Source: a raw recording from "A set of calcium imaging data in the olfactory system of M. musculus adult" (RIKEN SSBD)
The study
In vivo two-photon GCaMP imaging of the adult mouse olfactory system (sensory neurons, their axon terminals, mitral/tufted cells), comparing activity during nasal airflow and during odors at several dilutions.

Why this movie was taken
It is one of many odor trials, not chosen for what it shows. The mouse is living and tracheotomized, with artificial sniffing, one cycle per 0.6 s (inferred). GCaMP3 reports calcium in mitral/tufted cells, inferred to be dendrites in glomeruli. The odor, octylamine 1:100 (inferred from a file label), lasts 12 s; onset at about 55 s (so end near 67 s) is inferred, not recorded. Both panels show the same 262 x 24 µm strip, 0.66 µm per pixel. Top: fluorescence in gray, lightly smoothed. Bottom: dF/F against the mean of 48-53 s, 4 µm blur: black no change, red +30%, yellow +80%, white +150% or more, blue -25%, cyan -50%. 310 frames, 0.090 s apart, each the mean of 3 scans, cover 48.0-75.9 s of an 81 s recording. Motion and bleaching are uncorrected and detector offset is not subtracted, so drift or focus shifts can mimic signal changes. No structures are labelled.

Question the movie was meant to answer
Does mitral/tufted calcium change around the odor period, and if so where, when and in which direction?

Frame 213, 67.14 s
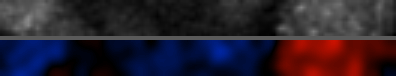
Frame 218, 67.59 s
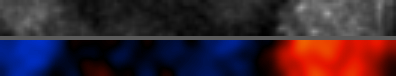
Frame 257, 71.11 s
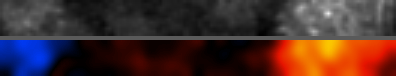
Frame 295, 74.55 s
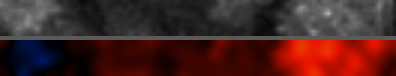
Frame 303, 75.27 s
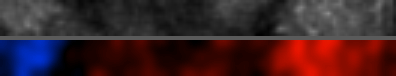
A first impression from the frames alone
The sniff rhythm changes hands: patch rhythmic at rest and far tufts not, then the reverse after odor. Seen: before odor the bright patch partly follows the 0.6 s sniff and the far tufts show no clear rhythm. After about 67.3 s the patch almost loses its sniff rhythm while staying mostly -12 to -20% for more than 8 s, and the far tufts keep pulsing to 75.90 s. Loss of rhythm together with loss of mean signal is what silencing of an airflow-driven input would give. Inhibition of the tufts alone could also do it, so the pairing is suggestive only. Inference: the resting patch brightness contains a tonic airflow-driven component that odor can remove for seconds, perhaps by adapting or blocking mechanosensitive sensory neurons. The far tufts may carry their rhythm from residual odor delivered by each sniff. Tissue pulsation fits poorly because it should not disappear from one end and appear at the other.

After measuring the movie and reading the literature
After odor, one glomerulus falls silent, another pulses
In 4 of 4 trials of one odor at one place, when the 12-second odor ends a spot in the mouse olfactory bulb that pulsed with each artificial sniff dims and almost stops pulsing for at least six seconds, while a second spot that showed no pulse at rest starts pulsing at odor onset and keeps pulsing after the odor.

What would settle the cause could not be run: no blank, no airflow stop and no sensory-terminal movie was offered. What follows is a pattern in one field and one odor, seen in 4 of 4 trials.

The mouse is tracheotomized and its nasal airflow is paced at one cycle per 0.6 s, so each glomerulus can be asked whether it follows. At rest the left patch does, by about 8% of its brightness; the right-hand tufts do not, their amplitude lying within noise. After odor the patch is 27-33% dimmer in gray, about 15-18% in the color panel, and its rhythm falls to 1-3%. With neuropil subtracted it falls to 0.2-1.5%. A rhythm scaled to the lower mean would have been detected. A small return by 72-76 s is above noise.

'Changes hands' needs correction. Tufts begin pulsing when odor arrives and continue; the patch pulses most during odor. The dim middle and a faint glomerulus pulse throughout, though more weakly late in odor, when they also sit below baseline. Airflow therefore continued, and any lost input is private to the patch.

Other patch fluctuations also shrink, though lower brightness alone reduces noise. I infer strongly reduced mitral/tufted activity. Lost excitatory drive is my first choice at about 40%, helped by printed work in which suppression went with less glutamate. Inhibition within the bulb is nearly as likely, about 35%: by one criterion tufts rise first in 3 of 4 trials and tie in one, by another the patch leads in 4 of 4. Neither airflow sensing nor trace odor is separated here.

The tuft rhythm also slips later during odor, from about 0.14-0.16 to 0.29-0.32 s after the middle's peak, in 4 of 4 trials and in every part of the tufts. Further slip after offset appears in 3 of 4 and is uneven. Delay with adaptation is known, by milliseconds to tens of milliseconds in spikes; slow GCaMP3 may exaggerate it.

Could the processing make this? Three-scan averaging leaves 6.7 samples per cycle; both panels show the patch loss; a fixed baseline cannot erase rhythm. Gray saturates in part of the patch early in odor, so amplitude there is underestimated, but not before or after. The unknown black level makes all percentages approximate.

The nearest paper opened reports suppression after odor of glomeruli active during it; what may be new is the coupled loss and gain of sniff rhythm. The likely source paper on phase coding could not be opened and may plot these trials.

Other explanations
1. Inhibition of the patch within the bulb (about 35%). For: sustained tuft rise starts before the sustained patch fall in 3 of 4 trials (67.05 v 67.23, 67.32 v 67.50, 67.05 v 67.23 s) and ties in the fourth (67.23 s); circuit mechanisms for OFF patterns are proposed in PMC13066794. Against: by half-change the patch leads in 4 of 4 (67.14-67.41 v 67.59-67.68 s), so order depends on the criterion and decides nothing; both ends rise together at odor onset; tufts decline by 76 s with little patch recovery.

2. After-hyperpolarization or calcium undershoot of the patch's own cells (about 17%). For: patch-specific, begins at offset. Against: lasts over 6 s, and the more strongly driven tufts rebound upward.

3. GCaMP3 nonlinearity: at lower calcium equal firing gives smaller signals. May explain part of the rhythm loss beyond the mean, not the fall of the mean. Untested.

4. Airflow stopped: excluded, since other regions pulse in 4 of 4 trials.

5. Motion, focus or bleaching (about 3%): small shifts, one patch, similar baselines (0.28-0.32) in four trials.

6. Tuft rhythm merely made visible by brightness: unlikely; pulses are plain at 65-67 s when the mean is near baseline.

7. Slip as filter artefact or neuropil mixing: unlikely; two methods and neuropil subtraction agree. Slow GCaMP3 decay and high calcium early in odor could distort absolute timing.

8. Sniff-linked inhibition of a tonic rebound, not delayed excitation, for the late tuft phase: about 30%.

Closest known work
Nearest opened: PMC13066794 (passages): mitral/tufted dendrites in glomeruli of awake mice; glomeruli active during odor are suppressed after it and others become active. Same: post-odor suppression of an ON glomerulus beside OFF activity. Differs: sniff rhythm was not treated in passages read; 5 s odors. Left as possibly new: the loss of a resting sniff rhythm with that suppression, and a rhythm gained and kept by the other end.

PMC4672005 (opened): adaptation delays mitral/tufted spikes (median 4 ms, sharp responses 15-24 ms by the seventh sniff), as does dilution. Same direction; here about 130-180 ms over 8 s in GCaMP3 (estimate).

PMC8059884 (passages): mitral/tufted glutamate and calcium; suppression shared by both signals. Differs: scored during odor.

PMC6597857 (passages): artificial inhalation; clean-air excitation and suppression. PMC7378796 (passages): resting sniff-locking. PMC13116878 (passages): resting glomerular activity depends partly on nasal airflow. PMC4585128 (passages): peripheral adaptation after 30 s odor. PMC3610170 (passages): habituating sniff-by-sniff imaging. PMC12506969 (passages): nasal airflow sensing. Patterson 2013 and Iwata 2017 not opened.

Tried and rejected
Stopped airflow: rejected. Motion, focus, bleaching: rejected as main causes. Rhythm loss as plain scaling with the mean: rejected by injection. Neuropil contamination: cannot make the loss, and probably supplies much of the small residual. 'Exchange at offset': rejected, tufts pulse from odor onset. My own earlier statements withdrawn after a check: that the patch clearly falls before the tufts rise, and that the slip continues smoothly across offset in every trial. Ten searches found no report of the pairing.

